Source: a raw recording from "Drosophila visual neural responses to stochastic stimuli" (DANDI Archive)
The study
The authors alter ion channel expression in single cell types of the fly motion-detection circuit and ask how the timing of excitatory and inhibitory inputs relates to the speed tuning of direction-selective T4 and T5 cells. Tm3 neurons are excitatory medulla inputs to T4.

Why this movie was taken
It is one of many recordings, collected to measure responses of circuit neurons to visual stimuli in control and manipulated flies. This female is a genetic control, going by its label (Tm3_GC6f_Mi1: Mi1 driver, no manipulation). Tm3 neurons in the optic lobe of the living fly express GCaMP6f (brighter when calcium rises), imaged by two-photon microscopy at 930 nm. One grey panel shows fluorescence; no structure is labelled. The clip is an excerpt (raw frames 3259-4038 of 11577), 4 raw frames averaged per frame: 195 frames, 0 to 59.69 s, about 0.31 s apart, assuming 13 Hz (the series header says 3 Hz, taken as an error). Stimulus content and times in this clip are not stored. Stored frames appear already motion-corrected, so black margins and jumps can occur; stripes or uniform flicker are probably stray stimulus light. Lightly smoothed, fixed contrast, enlarged 2x; bleaching not corrected; scale and orientation unknown.

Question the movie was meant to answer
Does Tm3 fluorescence change during the visual-stimulus session in this control fly and, if so, where and with what time course?

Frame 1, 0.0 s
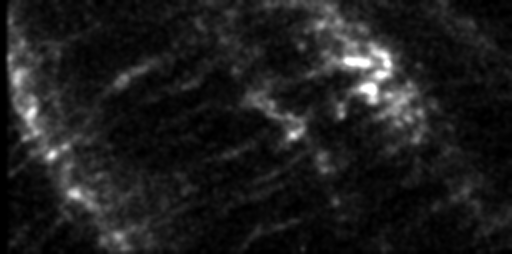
Tm3 neurons are columnar cells that carry brightness-increase (ON) signals through the fly's medulla. Known anatomy places their cell bodies outside the neuropil, with arbors in several medulla layers and an axon continuing to the lobula. In the usual circuit, lamina L1 cells report light changes to Tm3, and Tm3 then releases acetylcholine onto T4 dendrites in layer M10, where T4 compares neighbouring inputs to compute motion direction. When light rises over a column, Tm3 should depolarise, calcium should enter, and GCaMP6f should brighten within a fraction of a second, then fade more slowly. This control fly gives the normal size and timing of that input, against which channel-manipulated flies can be judged.

Here the neurons appear as layered arbors: a beaded band along one edge, a patchy intermediate tier, and a dense cluster on the far side, with thin, roughly parallel neurites running between them across dim neuropil. These tiers probably correspond to different Tm3 medulla layers, but without orientation I cannot say which is M10. A few swollen processes in the far cluster far outshine the rest. They could hold high calcium, or simply more indicator or denser membrane; only change over time can separate these.

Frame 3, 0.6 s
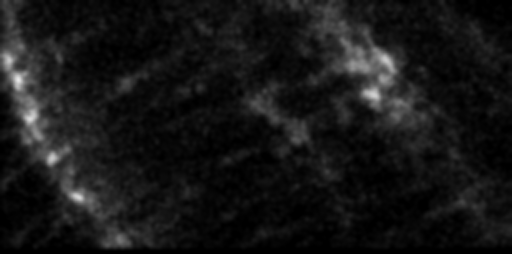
The Tm3 arbors in the far cluster and the intermediate tier lose much of their GCaMP6f signal. Most of the drop comes in the second half of this interval, but I would not yet call it a calcium fall. Unbinding of calcium from GCaMP6f after activity could dim Tm3 terminals this quickly. However, the swollen processes also lose their crisp outlines and the thin neurites between tiers fade with them, while the beaded band along the opposite edge stays bright and its upper beads even strengthen.

A change of shape together with brightness fits the brain shifting slightly in depth, so that the imaging plane cuts different parts of the same arbors; the frame margins also move at this moment. Fly brains often move this way when the animal pumps or struggles, though no cause is visible here. A real calcium decay in some layers may be mixed in. If the processes regain both sharpness and brightness together, movement becomes the better explanation.

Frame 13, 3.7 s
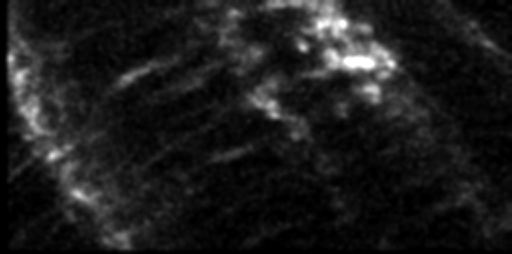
The Tm3 arbors regain strong GCaMP6f signal, in two steps that probably have different causes. By 1.5 s the far cluster has recovered crisp outlines and brightness together, as expected if the brain moved back toward its earlier depth, so movement now better explains much of the earlier dimming. Most arbors then dim together at 1.8 to 2.2 s, when arbors farther along the same layer briefly double in brightness and fade again; these could be other columns responding or a tilted plane. By 2.5 s the cluster is bright again.

The second step is abrupt and local: within about 0.3 s, from 3.4 to 3.7 s, the upper far-cluster processes become the brightest in the field and the upper intermediate tier lights up, while lower parts of both tiers stay level or dim. Tm3 arbors cross several layers and gather L1 input from several neighbouring columns (PMC4496578), so a local light increase could brighten a patch of retinotopic map in two tiers at once, and GCaMP6f rises fast enough. However, new beads and a fibre beyond the cluster appear too, and the image margin shifts, so a different slice of arbor may be in view. A calcium response would fade with these outlines preserved.

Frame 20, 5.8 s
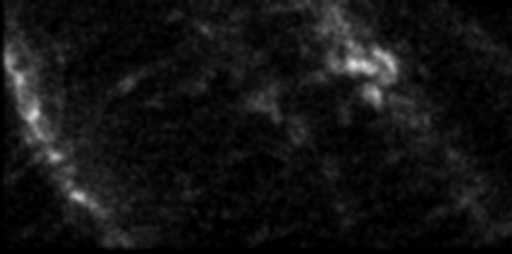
The upper Tm3 arbors hold a strong GCaMP6f signal for nearly 2 s and then lose it, probably through both calcium clearance and tissue movement. All far-cluster processes dim at 4.3 s and a rounded swelling beside the brightest process nearly vanishes. By 4.9 s the whole group is back: the bar-shaped process is slightly brighter than at 3.7 s, the uppermost arbors have regained most of their first peak, and the swelling and a lower knot of the intermediate tier return too. Thin neurites and the beaded band dip and recover with them, so this brief loss was probably a movement interrupting a sustained signal.

After 4.9 s the uppermost arbors fall by more than a third by 5.5 s while outlines stay crisp, as expected when calcium is cleared and GCaMP6f unbinds it, although the neurites weaken as well. From 5.5 to 5.8 s the cluster loses brightness and sharpness together and the neurites fade further, much as at 0.6 s, so movement shares in that last step. The 3.7 s brightening has therefore only partly met the test of a clean decay with outlines preserved. The next sharp frames will show how much of the loss was movement.

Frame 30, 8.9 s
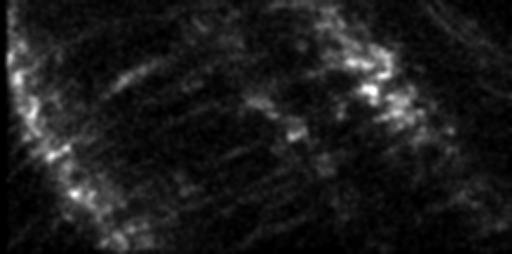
A small group of neighbouring Tm3 arbors probably becomes active at the end of this interval, the strongest candidate for a calcium response so far. Between 8.3 and 8.9 s, far-cluster arbors just below the bright swelling go from dim haze to a bright, beaded patch, more than doubling, and the lower knot of the intermediate tier brightens with them. The two lie roughly along the course of the neurites, as expected if the same cells filled with calcium in two layers. Unlike at 3.7 s, the adjacent bar and hook change little, and the swelling gains only about a third.

Before this, the upper terminals had probably cleared calcium. By 6.2 to 6.5 s the neurites and beaded band have recovered their brightness and outlines, yet the bar and the arbors above it stay at little over half their 4.9 s level. Movement alone would have returned them with the rest, so much of the 5.8 s loss was probably real. The broad dimming around 7.4 s and recovery by 8.0 s fit movement in depth better than local signalling.

Movement still cannot be excluded at 8.9 s, because thin neurites sharpen and the margin shifts. A fall in both spots over the next second or so, with the neighbours unchanged, would support calcium; the stimulus that might drive it remains unknown.

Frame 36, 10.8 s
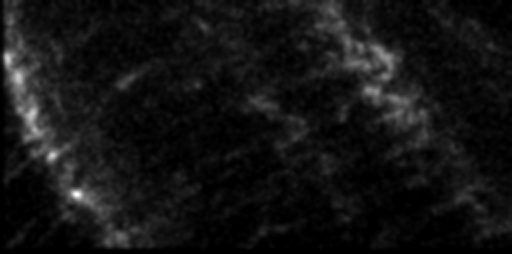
Tm3 terminals in the far cluster probably reach a calcium peak and then relax, the clearest such time course so far. The patch below the bright swelling gains another third or more by 9.5 s, and arbors just beyond it, probably in adjacent columns, brighten too. Meanwhile the bar dims slightly and the thick neurite near the beaded band fades, so a simple return to sharper depth does not explain the rise. The patch then falls step by step to less than half its peak by 10.8 s, while the hook, swelling and patch remain recognisable. A decline over about 1.3 s with outlines kept is what one expects as calcium is cleared and GCaMP6f unbinds it, unlike the abrupt, blurring losses at 0.6 and 5.8 s.

The test I set is only partly met. The bar, hook and swelling fall as well, so the decay involves more than the small group proposed at 8.9 s. The intermediate knot weakens from 9.2 s, before the far patch peaks, which weakens the case for one shared signal in both layers. The beaded band dims only about a tenth after 9.5 s, arguing against bleaching or a field-wide loss as the main cause, but a slow tilt in depth could still contribute.

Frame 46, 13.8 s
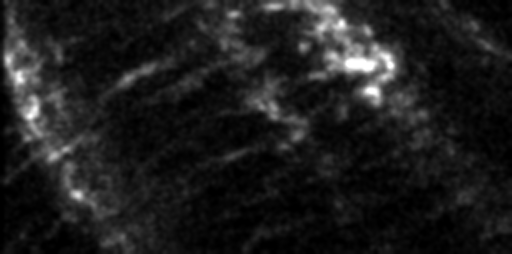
The upper Tm3 arbors light up abruptly at the end of this interval, probably through calcium entry and tissue movement together. Between 13.2 and 13.8 s the bar, hook and swelling roughly double with their outlines already recognisable at 12.9 s, as expected if GCaMP6f in the same terminals binds more calcium. The upper intermediate tier brightens too, while the patch active near 9 s stays at moderate brightness and then fades.

But the thin neurites sharpen, the fibre beyond the cluster reappears and the beaded band changes texture, so the plane has probably shifted as well. The pattern closely resembles 3.7 s, about 10 s earlier: a repeated stimulus could drive the same columns, or the brain could return to the same depth.

Before this, the far cluster dimmed until 11.7 s, then partly recovered along with the neurites. The bar regained all it had at 9.5 s, but the patch reached only about half its peak, which supports the calcium-decay reading at 10.8 s. Arbors farther along the same layer brighten at 11.7 s and again near 12.9 s, about 10 s after their first flash at 2.2 s. A third set of Tm3 columns may therefore respond in turn, though tilt could expose them too.

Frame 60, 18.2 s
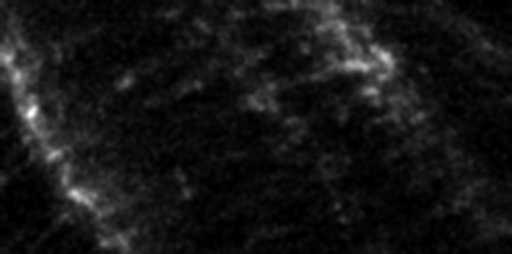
The upper far-cluster Tm3 terminals relax from their calcium peak, with a brief rebound on the way. From 13.8 to 15.1 s the bar loses about a quarter of its signal and the swelling more than a third, while outlines stay crisp, a pace that suits calcium clearance and GCaMP6f unbinding. Neurites fade over the same frames and partly return by 15.1 s without the terminals following, so a change of depth is not the whole cause.

At 15.4 s the bar, hook, swelling and upper intermediate tier all jump back for a single frame, and the beaded band rises slightly with them. Renewed input could do this, but so shared and brief a gain looks more like movement. By 16.0 s they have dropped again with some blur. At 16.6 s outlines and neurites are crisp and the band is nearly as bright as at 15.4 s, yet the terminals remain clearly dimmer, which favours lower calcium. Together these frames describe a decay over about 2 s, as expected if Tm3 responses are fairly transient, rather than a sustained response.

The upper intermediate tier follows much the same course, with a faster first step. At 18.2 s the neurites shrink to fragments as the cluster dims further, so this last loss probably includes movement.

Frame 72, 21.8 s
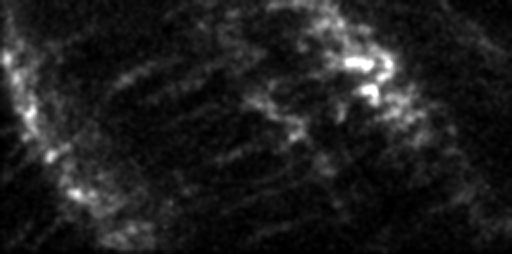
The lower Tm3 columns probably become active first, and at the end of this interval both column groups brighten together. Between 18.2 and 18.8 s the patch below the swelling nearly triples and the lower intermediate knot and lower neurites rise with it, while the arbors above the bar fade. This is about 10 s after the same arbors lit up near 9 s. The patch stays strong until 19.7 s. The whole field, including the beaded band, then dims and blurs at 20.3 to 20.6 s, which fits tissue movement, and the patch returns with the neurites by 20.9 s. Brightness that resumes after such a dip suggests the underlying calcium signal was sustained.

From 21.5 to 21.8 s the bar, hook and swelling brighten by roughly 40 to 80% with nearly the same outlines. Calcium entry could do this, since the bar gains far more than the beaded band. However, the upper and lower intermediate tiers, a neurite and the fibre beyond the cluster rise by about a quarter or more in the same step, so returning depth must supply a good part of the gain.

The balance between columns also changes. At 18.8 s the swelling and patch lead, but at 21.8 s the bar has caught up, so the upper columns now contribute as well.

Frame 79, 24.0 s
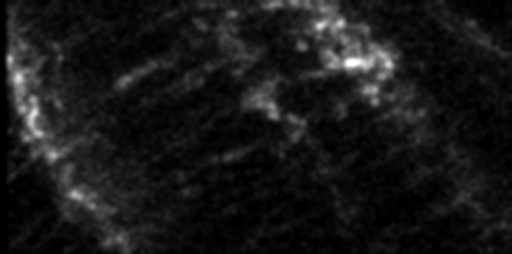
The lower Tm3 columns probably stay active until about 23.4 s, and then activity shifts abruptly to the upper columns. The bar, hook and swelling dim between 21.8 and 22.5 s with recognisable outlines, a pace that suits calcium clearance and GCaMP6f unbinding, although a neurite and the fibre fade with them. At 23.1 to 23.4 s the patch returns strongly, the swelling and hook more modestly, and the neurites and beaded band rise too, so returning depth probably re-exposes arbors that were still active.

By 24.0 s neighbouring terminals diverge: the bar, the arbors above it and the upper intermediate knot brighten, while the swelling dims and the patch falls to less than half its 23.4 s level. A light pattern moving off the lower columns and onto the upper ones could do this. The fibre beyond the cluster returns, new beads appear and the margin shifts, so a tilt in depth remains possible.

With 3.7 and 13.8 s, this makes three abrupt upper-arbor brightenings about 10 s apart, set between lower-column periods that began near 8.6 and 18.5 s. The brief rise at 21.8 s does not break this order, because the patch stayed bright through it. A fourth near 34 s would support a periodic cause, whether stimulus or movement.

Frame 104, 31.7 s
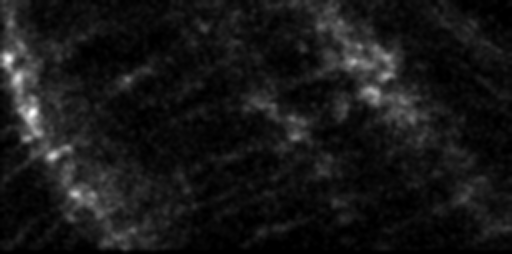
The upper Tm3 terminals probably reach a calcium peak and clear it, after which activity moves to lower neighbouring columns. The bar and the arbors above it peak at 24.3 to 24.6 s, when the neurites and the fibre beyond the cluster are also bright. By 25.2 s the thin neurites have lost nearly half their signal or more, yet the bar has fallen only about a tenth and the swelling is slightly brighter, all with the same outlines. A change of depth alone would not spare the terminals like this, so calcium entry is likely. By 25.8 s they have dropped steeply but remain recognisable, as expected from calcium clearance and GCaMP6f unbinding, with some softening from movement.

The patch below the swelling stays dim until 28.6 s and then brightens from 28.9 s, with the lower neurites, as the upper arbors stay low. Neurites sharpen too at 29.2 s, so depth may contribute, but at 30.5 s the patch is brighter still while those neurites have faded. Both patch and swelling weaken and blur by 31.7 s. This lower group also took over near 8.6 and 18.5 s, so two column groups appear to alternate, each for about 5 s of a 10 s cycle. A repeating stimulus would explain that, though rhythmic movement remains possible.

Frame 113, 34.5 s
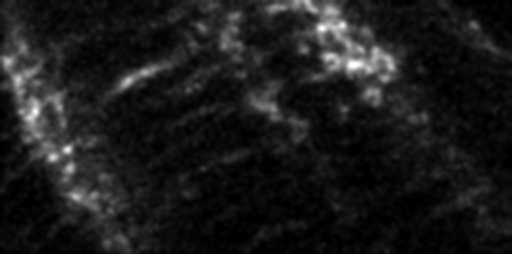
The upper Tm3 columns brighten again at the end of this interval, close to the time predicted at 24.0 s. With 3.7, 13.8 and 24.0 s, this makes four upper-arbor brightenings about 10 s apart, each taking over from a period when the lower columns lead, so a periodic cause is now well supported.

The event comes in two steps. At 33.8 s the bar, the arbors above it, the upper intermediate tier and the neurites all gain together, while the swelling stays nearly level and the patch drops. All dim again at 34.2 s, with the beaded band, probably through movement. At 34.5 s they return much stronger: the upper arbors nearly double in one step, while the lower arbors remain dim. Calcium entering only the upper columns could explain this bias. However, the thick neurite near the beaded band more than doubles, the fibre beyond the cluster returns and the beaded band brightens and changes texture, so a depth shift is part of this event. A periodic stimulus could also make the fly move, mixing both causes.

Earlier, the swelling, hook and lower knot sharpened together by 32.3 s, then faded until 33.5 s. So quick a recovery suggests movement caused much of the 31.7 s loss.

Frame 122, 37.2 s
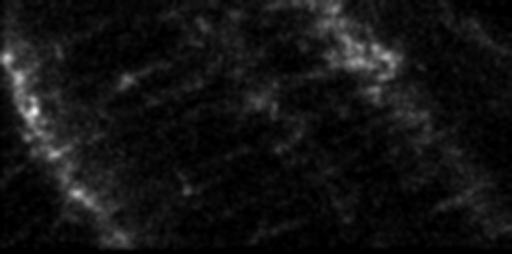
The upper Tm3 terminals probably clear calcium after the 34.5 s event, while the tissue also settles to another depth. The bar is slightly brighter at 34.8 s, with the arbors above it level. By 35.1 s the bar, those arbors and the upper intermediate tier have all lost signal, the thick neurite fades, the fibre beyond the cluster weakens and the beaded band narrows as its inner beads disappear, so this early loss looks largely like movement. The bar then fades more slowly and is a dim remnant by 36.3 s. From 35.4 to 36.0 s the beaded band changes little, so that later decline better suits calcium clearance and GCaMP6f unbinding, although the band dips at 36.3 s too.

At 36.6 to 36.9 s the bar, hook, swelling and a neurite rebound, then weaken by 37.2 s, more like a brief return in depth than new activity. Throughout, the patch below the swelling stays near its lowest level while the arbors above the bar recover after each dip, so the upper columns keep the lead.

All four upper brightenings have now been followed by a steep drop about 2 s later, which strengthens the case for a periodic cause without separating stimulus from movement.

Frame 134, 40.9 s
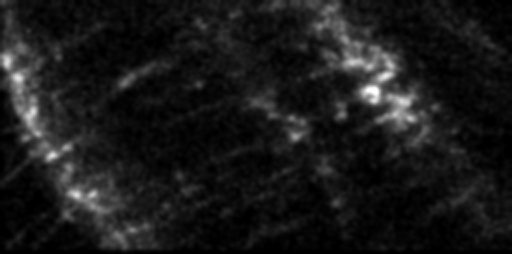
The lower Tm3 columns take over again and, by the end of this interval, are probably active in two layers at once. The upper columns lead first: the bar peaks at 38.5 s while the patch stays dim, but neurites and other arbors sharpen with it, so that peak is partly movement. At 39.1 s the bar weakens as the patch and lower neurites emerge. This is about 10 s after the lower group took over at 28.9 s, so the exchange is again on schedule.

The general blur at 39.4 to 39.7 s looks like movement and briefly hides the change. The patch returns at 40.0 s, and between 40.3 and 40.9 s the swelling more than doubles, the patch gains about 70% and the lower intermediate knot rises by half. The bar gains less and the beaded band under a fifth, so local calcium entry fits. However, several neurites also gain 40% or more, so returning focus must supply part of it.

Lower-group periods have now begun near 8.6, 18.5, 28.9 and 39.1 s, and upper ones near 3.7, 13.8, 24.0 and 34 s. Two groups of Tm3 columns exchanging the lead every 5 s is what a repeating, spatially patterned stimulus would produce, although movement tied to the same rhythm could look similar.

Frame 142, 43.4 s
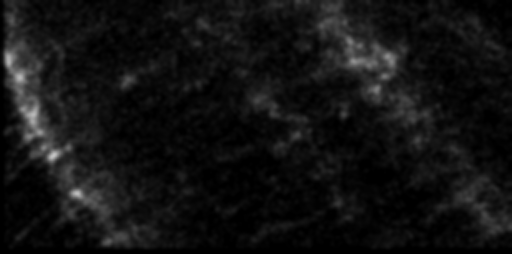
The lower Tm3 columns probably clear much of the calcium they gained at 40.9 s, yet keep the lead over the upper ones. By 41.2 s the swelling, patch and lower intermediate knot have fallen by more than a third with outlines still recognisable, but the bar, a neurite and the beaded band fall in the same step, so movement shares in it. By 41.8 s the bar and hook regain much of their brightness while the swelling and patch stay near 60% of their peak. That difference between neighbours suits local calcium clearance and GCaMP6f unbinding. The patch remains well above its level before 39 s until 42.8 s, so activity there probably continues at a lower level.

The later loss looks more mechanical. From 42.8 to 43.1 s the bar and hook blur together and the neurites fade. At 43.4 s some upper outlines sharpen, yet the swelling and patch are dimmer still. The beaded band has also lost about a fifth since 40.9 s, so part of the loss is shared by the whole tissue rather than local. Arbors farther along the far layer brighten slightly as the margin shifts, which could be new columns responding or a tilted plane. No upper-column surge has appeared by 43.4 s; the 10 s cycle would predict one around 44 s.

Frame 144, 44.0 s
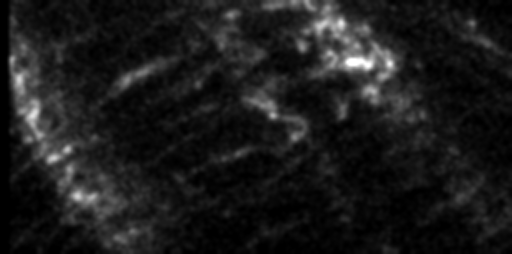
The upper Tm3 columns brighten on schedule, probably through calcium entry combined with another depth shift. This fifth upper-arbor event, after 3.7, 13.8, 24.0 and 34.5 s, meets the prediction of about 44 s. Each has followed a period led by the lower columns, which makes a periodic cause considerably more likely.

The whole tissue first dims and blurs at 43.7 s, when even the beaded band reaches its lowest level so far. Within one step the bar then becomes the brightest terminal in the field and both it and the arbors above it rise more than 2.5-fold, while the swelling gains about half as much in proportion and the beaded band recovers by about 30%. Part of the jump is therefore a return of depth shared by every tier, and the excess in the bar and upper arbors suits calcium entering the upper columns. Several neurites, a curled intermediate process and the fibre beyond the cluster sharpen together as the margin shifts, so movement clearly contributes. The farther arbors that brightened at 43.4 s fade again, which favours a tilted plane over new columns responding there. If the bar outlasts these neurites, or later falls while they are sharp, calcium is the better explanation.

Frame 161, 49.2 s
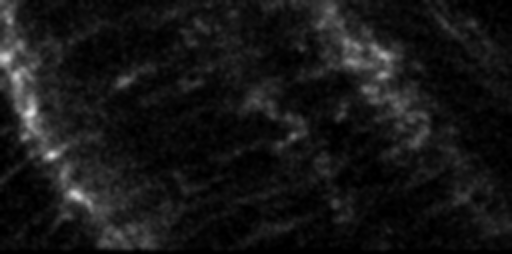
The upper Tm3 columns probably reach a calcium peak, clear much of it, and then yield the lead to the lower columns. By 44.6 s the bar rises by another quarter with the same outlines, and by 44.9 s it still exceeds its 44.0 s level while several neurites, the curled intermediate process and the fibre beyond the cluster have faded. A simple return to sharper depth would not produce that, so calcium entry is likely. The steep loss by 45.8 s includes blur and thus movement. At 46.8 s, however, the thick neurite near the beaded band is brighter than at 44.0 s and the band is near its highest level, yet the bar stays far below its peak, which favours calcium clearance and GCaMP6f unbinding. My neurite test is only partly met, because others had already faded.

At 48.0 to 48.3 s the swelling matches or exceeds the bar, while the patch below it stays dim. The real handover comes at 48.9 to 49.2 s: the bar and upper arbors dim while the patch, arbors farther along the layer and the lower neurites emerge. The beaded band changes little in total brightness but narrows, so tilt may contribute. Even so, the exchange falls about 10 s after the one at 39.1 s, as expected if a repeating input now drives the lower columns.

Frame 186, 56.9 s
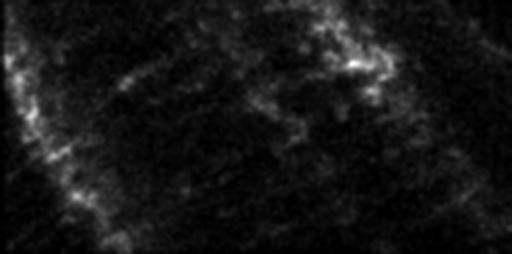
The lower Tm3 columns probably stay active for about 5 s, joined late by the bar and hook, before the lead passes back to the upper columns. At 49.5 s the patch and lower neurites brighten sharply while the bar remains dim. After a general dip near 50.5 s, the swelling, lower intermediate knot and bar build up in steps, with dips shared by the neurites that look like movement. The swelling reaches about twice its 50.5 s level at 53.8 s, in nearly the same shape, and the bar nearly doubles. That favours calcium entry, although sharpening neurites show that depth contributes.

By 54.5 s neighbours diverge. The swelling, patch and lower knot lose about half their signal in two frames, while the arbors above the bar and the upper intermediate tier strengthen slightly and the bar fades only a little. This sixth switch comes on time, near 54 s, which supports a periodic cause. But its upper rise is weak, under half again over the preceding level, where earlier ones more than doubled. Adaptation, lower contrast in the stimulus or a different depth could each weaken it.

At 55.7 s the cluster dims and the swelling almost disappears. The bar and, partly, the swelling rebound by 56.6 s, so that loss was probably largely movement, and a clean calcium decay cannot be read from it.

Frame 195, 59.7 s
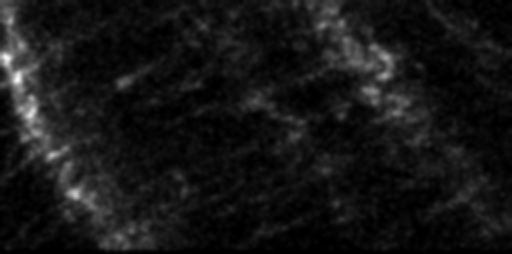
The upper Tm3 terminals probably reach one more brief calcium peak, and the lower columns then begin to take over. The bar, hook and swelling brighten by 57.2 s in the same shapes while the thin neurites fade, which favours calcium. They then fall steeply by 57.5 s together with the neurites, so movement shares in that drop. By 58.8 s the outlines and the thin neurite reaching the bar are crisp again, yet all three terminals stay well below their peak, consistent with calcium clearance and GCaMP6f unbinding, though the beaded band is dim too.

From 59.1 to 59.7 s the bar fades to haze while the hook and swelling persist and the patch and lower neurites emerge. This comes about 10 s after the handover at 49 s, as the cycle predicts, although the beaded band narrows, so tilt may add to it.

Over the clip, Tm3 fluorescence changes mainly in the far cluster, where upper and lower column groups exchange the lead about every 5 s. Other control recordings of this dataset also fluctuate with a period near 10 s, so a repeating stimulus probably sets the rhythm. Shorter dips shared by every tier are mostly movement. Without stimulus times, visual responses cannot be proved.

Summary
Tm3 neurons relay brightness increases through the fly medulla and excite T4 dendrites in layer M10. Calcium entry during activity brightens their GCaMP6f; clearance dims it. The arbors form three tiers, probably different layers, joined by thin neurites. The far cluster changes most, while the beaded band stays comparatively steady, drifting down by only about 7% over the clip.

Two neighbouring groups of columns exchange the lead about every 5 s. Upper arbors take over near 3.7, 13.8, 24.0, 34, 44.0 and 54.5 s, and lower arbors near 8.6, 18.5, 28.9, 39.1, 49 and 59 s, a cycle of about 10.1 s seen in the far and intermediate tiers. Most upper onsets at least double the arbors above the bar within a second; the last is much weaker. Brief rises at 21.8, 38.5 and 57.2 s fall within these periods and do not change which group leads. Arbors farther along the far layer flash near 2.2 and 12 to 13 s. Short dips, such as 0.6, 20.6 and 43.7 s, are shared by terminals and neurites, often with the beaded band, and are mostly tissue movement.

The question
Yes, Tm3 fluorescence changes clearly, mainly in the far cluster and also in the intermediate tier. It often rises within 0.3 to 1 s and falls over about 1 to 2 s, with a lower level often held for the rest of each 5 s period. The best evidence for calcium is at 8.9–9.5, 24.3–25.2 and 44.0–46.8 s, when recognisable terminals rise, or hold their signal, while nearby neurites fade, or stay dim after structures outside them recover. The alternation itself is hard to explain by bleaching or a field-wide change, because neighbouring arbors in one layer change in opposite directions, and the beaded band shows no 10 s cycle. A 10 s cycle also appears in four other control recordings of this dataset, so a repeating visual stimulus is the likeliest pacemaker. However, neurites, the fibre beyond the cluster and the frame margins change at many switches, and neurites may themselves carry calcium, so movement locked to the same rhythm is not excluded. Without stimulus times, the movie cannot prove that these are visual responses.

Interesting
First, the lead passes between neighbouring column groups about every 5 s. They may have different receptive fields and be driven in turn by a patterned stimulus, or a rhythmic tilt could expose different arbors. I am confident in the recurrence and moderately confident that a stimulus sets it. Aligning the full recording to stimulus times, with a calcium-insensitive red marker in Tm3, would test this.

Second, each upper period starts with a strong peak that shrinks within about 2 s, although that group keeps the lead. Tm3 may adapt to a sustained input, or movement at the switch may exaggerate the start. My confidence is moderate to low. Presenting 5 s steps of light, and mapping receptive fields with small flashes during volumetric imaging, would separate these.

Third, far-cluster terminals fluctuate strongly while the beaded band barely does. Tm3 calcium may be compartmentalised by layer, or the band may hold more indicator, come from other columns or be less sensitive to tilt. In another control recording, a band along one edge follows the 10 s cycle strongly, so steadiness is not a fixed property of such bands. My confidence is low. Imaging all layers of single, sparsely labelled Tm3 cells, with the red marker, would test this.

